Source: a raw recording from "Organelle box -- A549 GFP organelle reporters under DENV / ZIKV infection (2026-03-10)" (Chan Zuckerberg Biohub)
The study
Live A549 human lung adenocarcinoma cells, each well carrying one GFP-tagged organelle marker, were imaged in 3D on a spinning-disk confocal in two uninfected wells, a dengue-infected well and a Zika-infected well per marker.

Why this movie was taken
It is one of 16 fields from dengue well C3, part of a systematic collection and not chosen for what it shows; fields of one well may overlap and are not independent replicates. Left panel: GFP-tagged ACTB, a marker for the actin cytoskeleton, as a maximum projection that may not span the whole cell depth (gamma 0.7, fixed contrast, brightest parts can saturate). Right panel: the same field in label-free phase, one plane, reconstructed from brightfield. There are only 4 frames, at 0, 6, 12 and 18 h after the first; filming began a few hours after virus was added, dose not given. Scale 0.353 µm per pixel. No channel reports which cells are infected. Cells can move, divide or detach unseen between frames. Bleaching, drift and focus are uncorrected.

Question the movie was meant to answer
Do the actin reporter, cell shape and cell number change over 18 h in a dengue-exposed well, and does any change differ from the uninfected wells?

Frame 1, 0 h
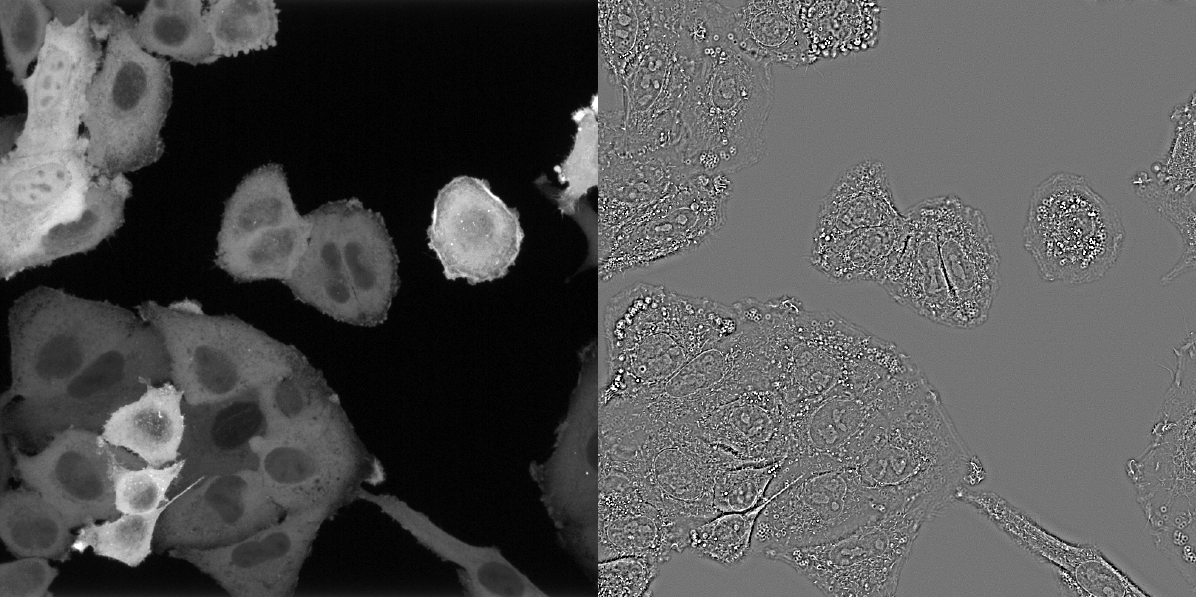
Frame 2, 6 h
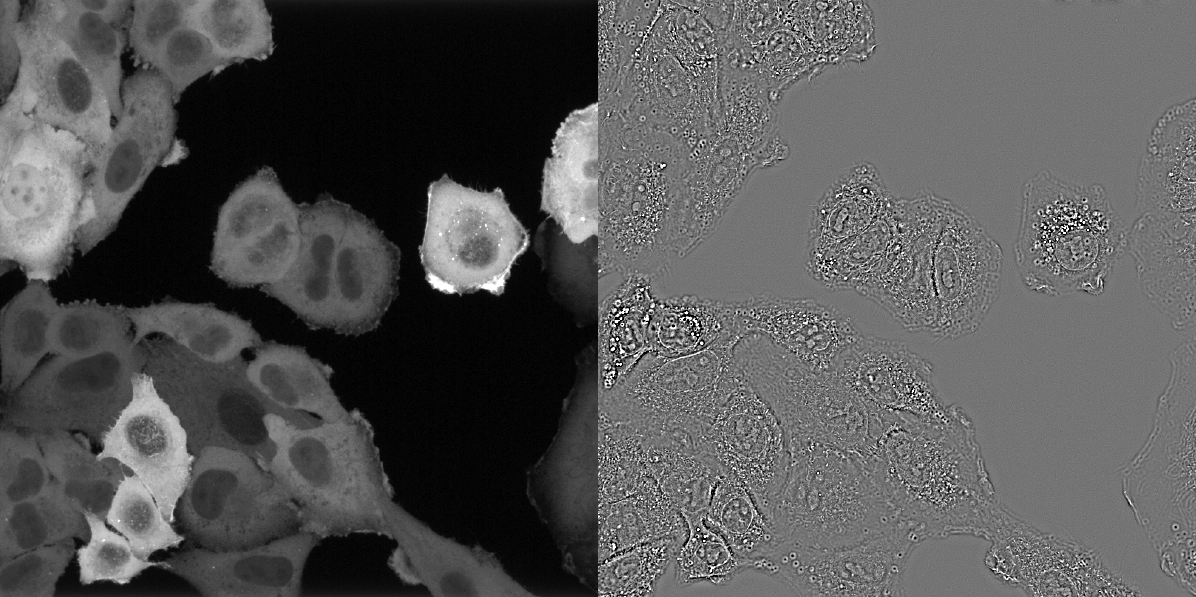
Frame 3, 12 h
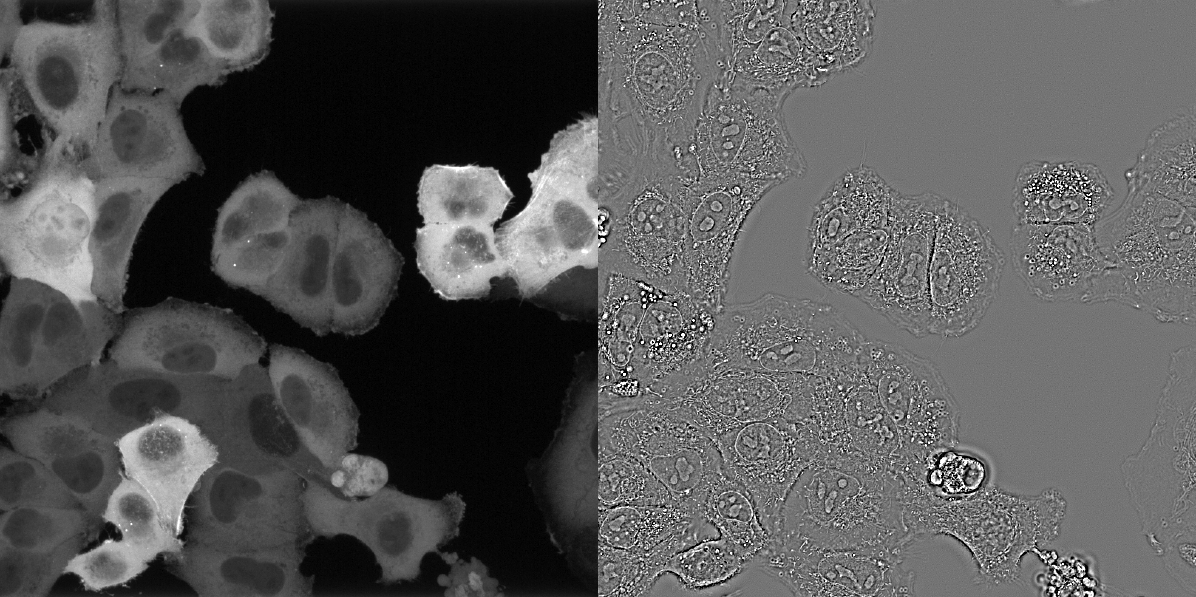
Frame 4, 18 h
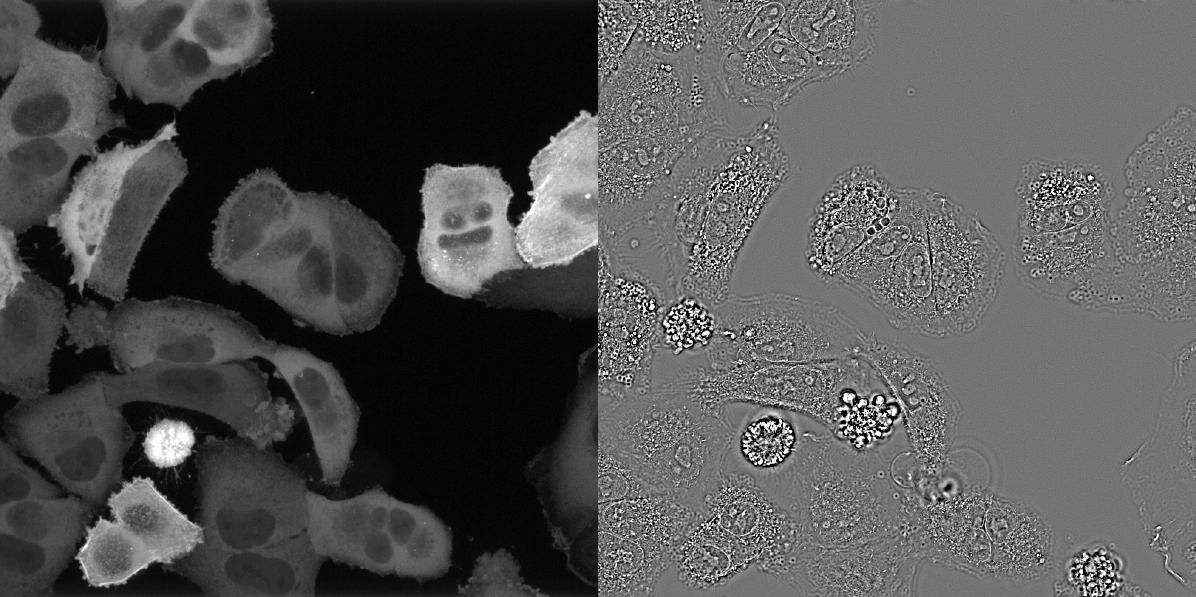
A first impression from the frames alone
Vacuoles form a beaded arc around a large GFP-poor centre. At 18 h the cell's centre is a broad, smooth, GFP-poor area bordered by small dark holes and surrounded by a brighter, scalloped rim. Phase shows coarse granules in the same cell. The arc arrangement is more specific than general vacuolation: something large seems to displace cytosol, such as a swollen organelle mass, a giant vacuole or an enlarged nucleus, with vacuoles pushed to its edge. The directly attached neighbour is much less affected, so the response is cell-specific. Infection is possible but unmarked.

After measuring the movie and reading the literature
Vacuoles border the nucleus and its organelle patch
In one cell of a dengue-exposed well, small bubbles appeared between 12 and 18 h around a dim centre that turns out to be the nucleus plus a patch of packed organelles, and two cells in another field of the same well show a similar layout more clearly, but nothing shows that any of them was infected.

Limits first: there is no stack, organelle or vacuole label, infection marker or second dengue well, so what the vacuoles are, and whether dengue caused them, is untested.

A cell that fills with vacuoles is usually stressed, and where they sit tells what occupies the rest of its cytoplasm. The first reader saw, at 18 h, a beaded arc of dark holes around a broad area poor in actin-GFP, and proposed that something large was displacing the cytosol.

The arc is real. Holes that are dark in GFP and ringed in phase number 0, 0, 1 and 12 in this cell at 0, 6, 12 and 18 h, and 0 throughout in its attached neighbour. Seven measured holes are 1.5-3.2 µm wide. The maximum projection could hide vacuoles over the thick centre and so sharpen the arc, but could not create holes that match rings in a separate phase plane.

The centre is no mystery object. Phase shows a nucleus with envelope and nucleolus at lower left and a granular patch beside it. Hand outlines give 318 µm2 for the centre, 101 for the nucleus and about 190-218 for the patch, the lower value after removing holes. Both parts existed at 12 h, and patch GFP was 0.82 of the rim at both times. An uninfected cell also has a dim patch beside its nucleus (0.73 of cytosol). A single giant vacuole or an enlarged nucleus alone is therefore very unlikely; "organelle mass" fits but is not shown to be swollen.

The layout recurs in two DENV_5 cells, one with vacuoles nearly all round and one with an arc, none at 12 h. So 3 of 3 clear whole cells found have vacuoles mainly around nucleus and patch, though in the target 3 of 13 GFP holes lie inside the outline by over 1 µm. DENV_12 and two uninfected fields show none; the detector's control hits that I viewed were gaps, edges or a rounded cell. Two of three dengue fields against none of two controls is weak (0.3 by chance, one well), so I put dengue as cause at 0.45. Stress, light damage and macropinosome swelling remain.

The record has no paper. Nearest opened is PMC10754076, perinuclear flavivirus compartments including dengue; vacuolation is known for Zika (PMC7508361; PMC9555206). I found no report of vacuoles bordering such a patch in dengue-exposed A549 cells, but the key vacuolation paper could not be opened.

Deciding test: label ER, endosomes and dengue antigen and film every 10-15 min from 12 to 18 h. Vacuoles outside an antigen-rich ER zone would support exclusion by a replication compartment; the same ring in antigen-negative cells would favour general stress.

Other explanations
1) One giant vacuole as centre: phase shows nucleus and dense grains, no single large ring; <0.03. 2) Enlarged nucleus alone: its outline is 101 of 318 µm2; 0.03. 3) Virus-remodelled ER compartment as the granular zone: about 190-218 µm2 lies in the 50-300 µm2 reported for Zika compartments, but a dim patch also occurs in an uninfected cell (zone/cytosol 0.73) and in the neighbour at 12 h; 0.25, not distinguishable. 4) Projection: a maximum projection can hide vacuoles over the thick centre under brighter cytosol and so exaggerate a ring; it cannot create holes that coincide with rings in the separate phase plane (12 of 13). In DENV_5 the single phase plane also shows vacuoles outside a granular patch. Projection as sole cause 0.05; as partial cause of the arc shape in the target 0.25. Four frames 6 h apart cannot show order or speed of formation. 5) Stress, light damage, macropinosome swelling or early death without virus: not excluded, about 0.5. Blebs also occur in a Zika-well cell at 0 h. 6) Detector artefact: the control clusters viewed lie at gaps between cells, edges or rounded cells.

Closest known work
Nearest opened: PMC10754076 (passages): flaviviruses, dengue included, gather ER into perinuclear compartments, 50-300 µm2 for Zika. Same: position and size of a zone beside the nucleus. Differs: ER and viral markers; no vacuole ring in the passages read. PMC11496782 (opened): label-free phase of Japanese encephalitis virus in Vero cells shows perinuclear convoluted membranes and bulky areas at 24 h; no vacuole ring in the text read. PMC7508361 (passages): Zika in human myoblasts gives paraptosis-like vacuolation; other virus and cell, 48 h. PMC9555206 (passages): Zika-induced vacuoles in neural progenitors. PMC5470047 (Monel et al. 2017): not in the open collection. PMC8121593 (abstract only): dengue vacuolates monocytic phagocytes in blood culture. PMC9267113 (abstract only): a drug vacuolates A549 without virus. Left as new: only the placement of vacuoles around nucleus and granular patch, in three cells.

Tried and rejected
Against the reading: GFP-only detectors did not separate dengue from control fields (1.7-2.4 per 1000 px throughout; clusters up to 16 in a control). With a phase-ring condition the target's cluster (8) was smaller than a control false cluster (10), settled only by eye as a gap between cells; it also marked filopodia bases and edge bubbles in DENV_5, so field-wide counts are not used. Within one outlined cell over time it did discriminate (0, 0, 1, 12). Phase roughness at 18 h (area fraction above 60: dengue 0.093, 0.022, 0.095; Zika 0.079; control 0.016, 0.013) is suggestive only: DENV_12 is near control and rounded or dying cells are included. Three holes inside the centre outline and the reduced zone area (190, not 218 µm2) weaken strict exclusion and growth. GFP-poorness of the DENV_5 patch at 18 h is by eye: patch 354, discs between vacuoles 272 and 352, probably contaminated by vacuoles; at 12 h it was 462 against cytosol 585. Misplaced discs discarded: 'cyt 75' (off the cell) and 'vac 219,88' = 316.

